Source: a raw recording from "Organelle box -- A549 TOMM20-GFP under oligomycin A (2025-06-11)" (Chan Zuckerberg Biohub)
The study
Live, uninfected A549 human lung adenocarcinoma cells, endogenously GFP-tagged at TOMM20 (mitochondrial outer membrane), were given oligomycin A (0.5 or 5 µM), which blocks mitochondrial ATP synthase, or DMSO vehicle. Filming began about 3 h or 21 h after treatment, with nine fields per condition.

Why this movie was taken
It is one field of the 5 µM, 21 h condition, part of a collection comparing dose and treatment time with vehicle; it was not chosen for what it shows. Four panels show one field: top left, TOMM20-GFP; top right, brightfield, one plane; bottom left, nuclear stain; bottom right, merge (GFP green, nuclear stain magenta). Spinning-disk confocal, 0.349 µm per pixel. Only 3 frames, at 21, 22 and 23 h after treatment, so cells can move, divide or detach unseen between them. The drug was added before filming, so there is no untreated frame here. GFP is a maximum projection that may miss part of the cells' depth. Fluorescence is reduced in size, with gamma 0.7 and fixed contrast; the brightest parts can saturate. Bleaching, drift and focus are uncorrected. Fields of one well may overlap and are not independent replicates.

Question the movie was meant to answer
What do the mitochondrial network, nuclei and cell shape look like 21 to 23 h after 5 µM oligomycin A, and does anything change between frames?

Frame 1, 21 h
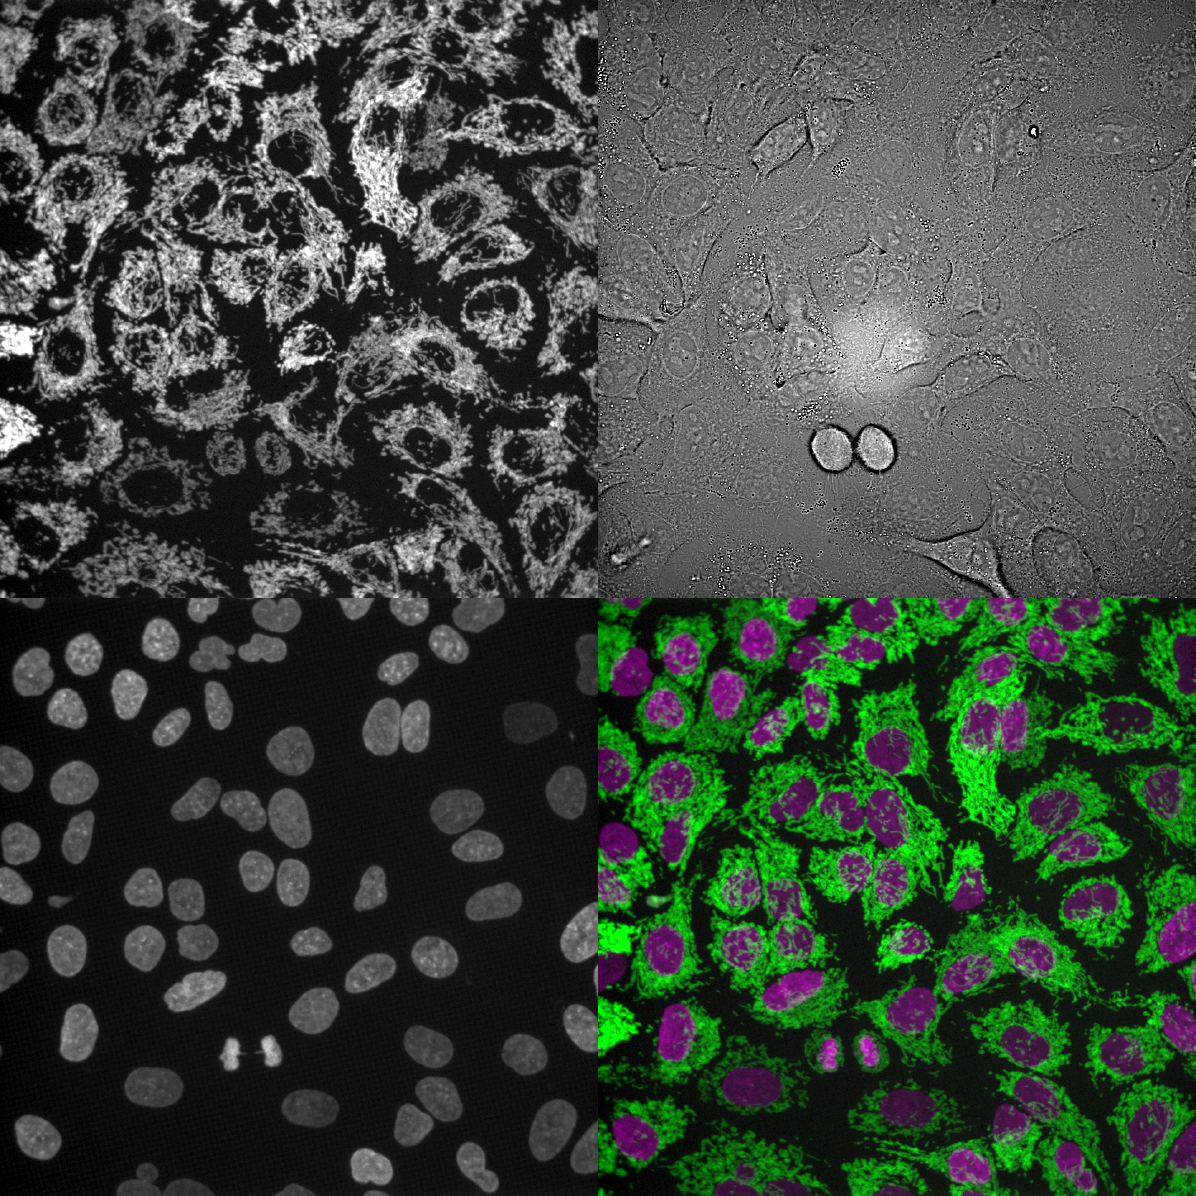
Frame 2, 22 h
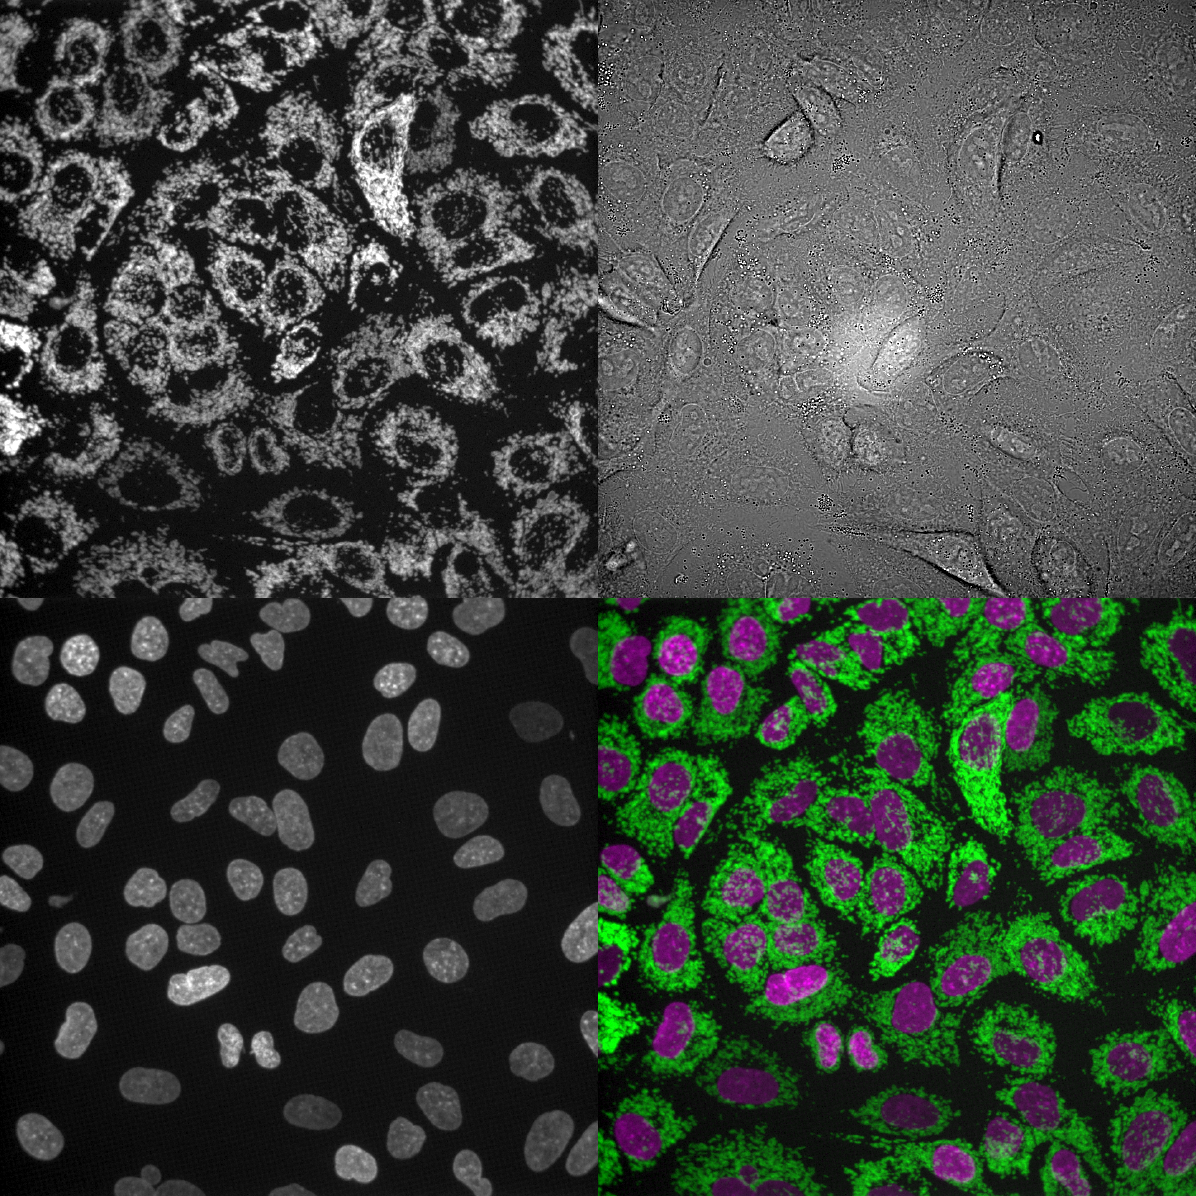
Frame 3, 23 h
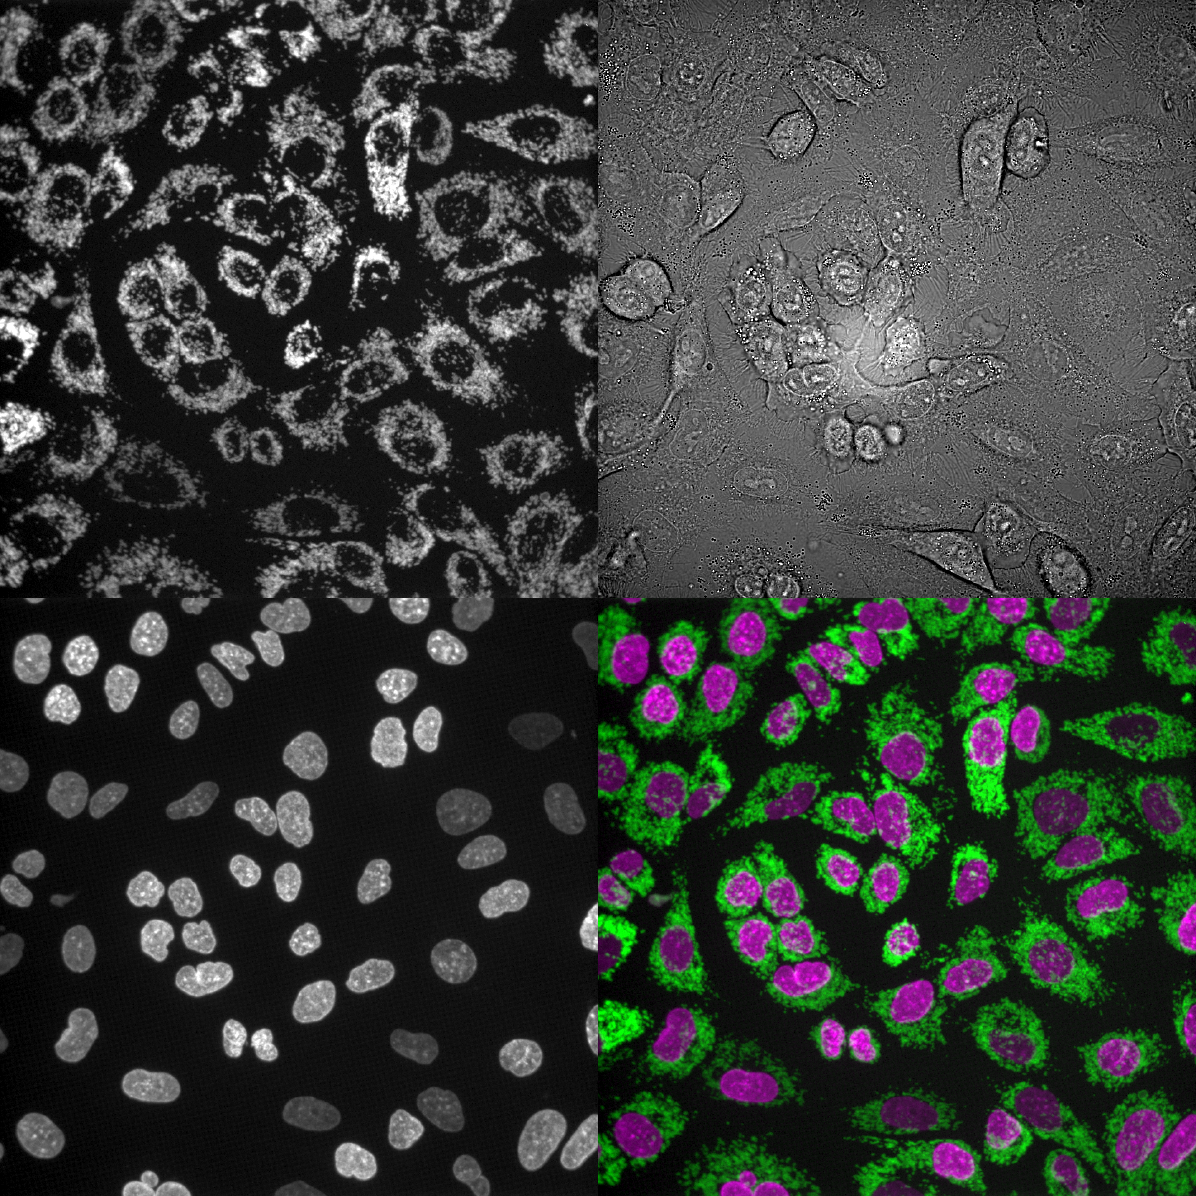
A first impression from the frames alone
Paired inward DNA threads with an unstained gap, leaving stubs and lobed daughter nuclei. Seen: at 21 h each chromatin mass sends a thin thread toward the other, with a short unstained interval between tips; short stubs remain at 22 h and both nuclei become lobed. Inference: the gap may lie where the furrow or midbody narrows the connection, so a chromatin bridge could be thinned below detection or recently cut. Trailing arms are an alternative. The stubs might later shape nuclear lobes. A link to low ATP or oligomycin is only a guess in an aneuploid cancer line.

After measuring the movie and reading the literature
DNA spikes facing each other in a division
In one dividing lung cancer cell, each separating DNA mass points a thin spike at the other across an unstained gap of roughly 2 micrometres; this could be a broken or over-thinned DNA bridge or a pair of slow chromosome arms, and nothing ties it to the drug.

When a cell divides, its two chromosome sets should part cleanly. Sometimes a strand of DNA stays stretched between them; sometimes a long chromosome has arms that lag and point back toward the middle. One cell in this movie shows one of these, and the images cannot say which: there is no midbody, PICH or histone marker, no z-stack and no frame between 21 and 22 h.

What is seen, in 1 division. At 21 h after oligomycin the cell is pinched into two round halves with chromatin masses 14 µm apart. Each mass sends a spike about 3 µm long toward the other; the two are almost in line. Between the tips is an unstained interval of 2.1 µm at middling thresholds, 1.4-3.1 µm over the range tried, in the mitochondria-free cleft. It is not caused by display clipping or compression blocking, but an unrecorded choice of plane or projection could have hidden part of a tilted link or aligned two separate arms. At 22 h short stubs face each other, and the left one persists at 23 h.

What went against a clean break. The gap holds a weak, diffuse excess at the noise limit. Injected threads show that a link of 10% of spike brightness would usually be missed and one of 20% nearly always found. So the gap is unstained only within that limit.

What is inferred. A connection that has parted or thinned below detection fits the mirrored, tapering shape (50%). The closest paper calls a bridge broken when the DAPI gap exceeds 2 µm (PMC12528419), which this cell meets only at some thresholds; dye-negative DNA can join such tips (PMC5813243, PMC6316547). Two arms of one late-separating sister pair would also be collinear and would retract (43%). Most bridges in three other cell types did not break in anaphase (PMC4718638).

Two further links fail. The waisted daughter nuclei are not distinctive: indented nuclei were 30 of 282 nucleus-frames in 5 µM and 28 of 168 in vehicle, and the stubs are not clearly at the waists. A drug effect is untested: five other movies gave no analysable division at this stage, one edge-cut rounded cell could not be read, and about ten close nuclear pairs showed no clear thread. Two searches gave no report of oligomycin causing bridges.

The record has no paper and mentions no mitosis. The spikes stand, the interpretation stays open, and the phenomenon is a familiar one seen once. PICH, a midbody marker and counts of many vehicle and treated anaphases would settle it.

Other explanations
1. Trailing arms of one long or late-separating sister pair, already apart (0.43). FOR: sister arms are expected to be collinear and symmetric and to retract into stubs; the left mass also has an outward bump, so arms protrude elsewhere; division proceeds to two nuclei with no micronucleus seen between them. AGAINST: the spikes reach nearly to the cleft when the cell is already dumbbell-shaped. Test needed: separated telomeres or absence of PICH; cannot be run here.
2. Projection or plane effect making the gap or the alignment (counted within the two readings above, since the spikes remain); untestable. Compression, clipping or saturation artefact: <0.03, against by checks.
3. Overlying debris or other stained material (0.03). AGAINST: paired, attached to the masses, not found elsewhere by the detector.
Separate causal claims. Oligomycin or low ATP as cause: <0.05; 1 treated division, 0 comparable vehicle divisions, no supporting paper in two searches. Stubs cause nuclear lobes: 0.1; indented nuclei are no rarer in vehicle (28 of 168 vs 30 of 282) and stubs are not clearly at the waists.

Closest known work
Nearest: PMC12528419 (opened, passages read): chromatin bridges in HeLa and BE cells; broken defined as a DAPI gap above 2 µm; nuclei joined by bridges change shape. Same: gap between facing DNA stubs. Differs: canal and envelope markers, perturbations, counts. Left as new here: only the setting (one live A549 division under oligomycin), no new mechanism.
PMC4855533 (opened, passages read): broken DNA bridges in 2-3% of control telophase cells and 30-36% after Clk inhibition or depletion. Same: parted bridges occur in controls. Differs: HeLa/BE, fixed and marked.
PMC4718638 (opened, passages read): anaphase bridges in vHMEC, PtK1 and HeLa; most do not break in anaphase. Argues against assuming breakage.
PMC5813243 (opened, passages read): chromatin bridges tethered by a PICH-positive ultrafine bridge in 53BP1-depleted cells. Same: possible dye-negative middle. Differs: PICH shown.
PMC6316547 (opened, passages read): review; ultrafine bridges do not take DNA dye.
PMC10131833 (opened, passages read): ANKLE1 at the midbody cleaves bridges; unresolved ones broken by actomyosin.
PMC6255871 (not opened; search result only): oligomycin and ATP in glioma cells; no chromosome segregation in what was shown.

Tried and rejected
First protrusion detector missed the known spikes, so its null was discarded. A second found them but flagged many dim nuclear rims; a third found both spikes in frame 1 but not the stubs at 22-23 h. Brightfield-GFP cross-correlation gave a flat weak peak (0.167 versus 0.148 at zero shift) and was not used. My first limit on a hidden link (about 10%) failed an injection test and was withdrawn in favour of about 20%. Lobing as a consequence of the stubs was rejected as unsupported. Searches for A549 bridge frequency and for oligomycin with segregation errors returned nothing on point.

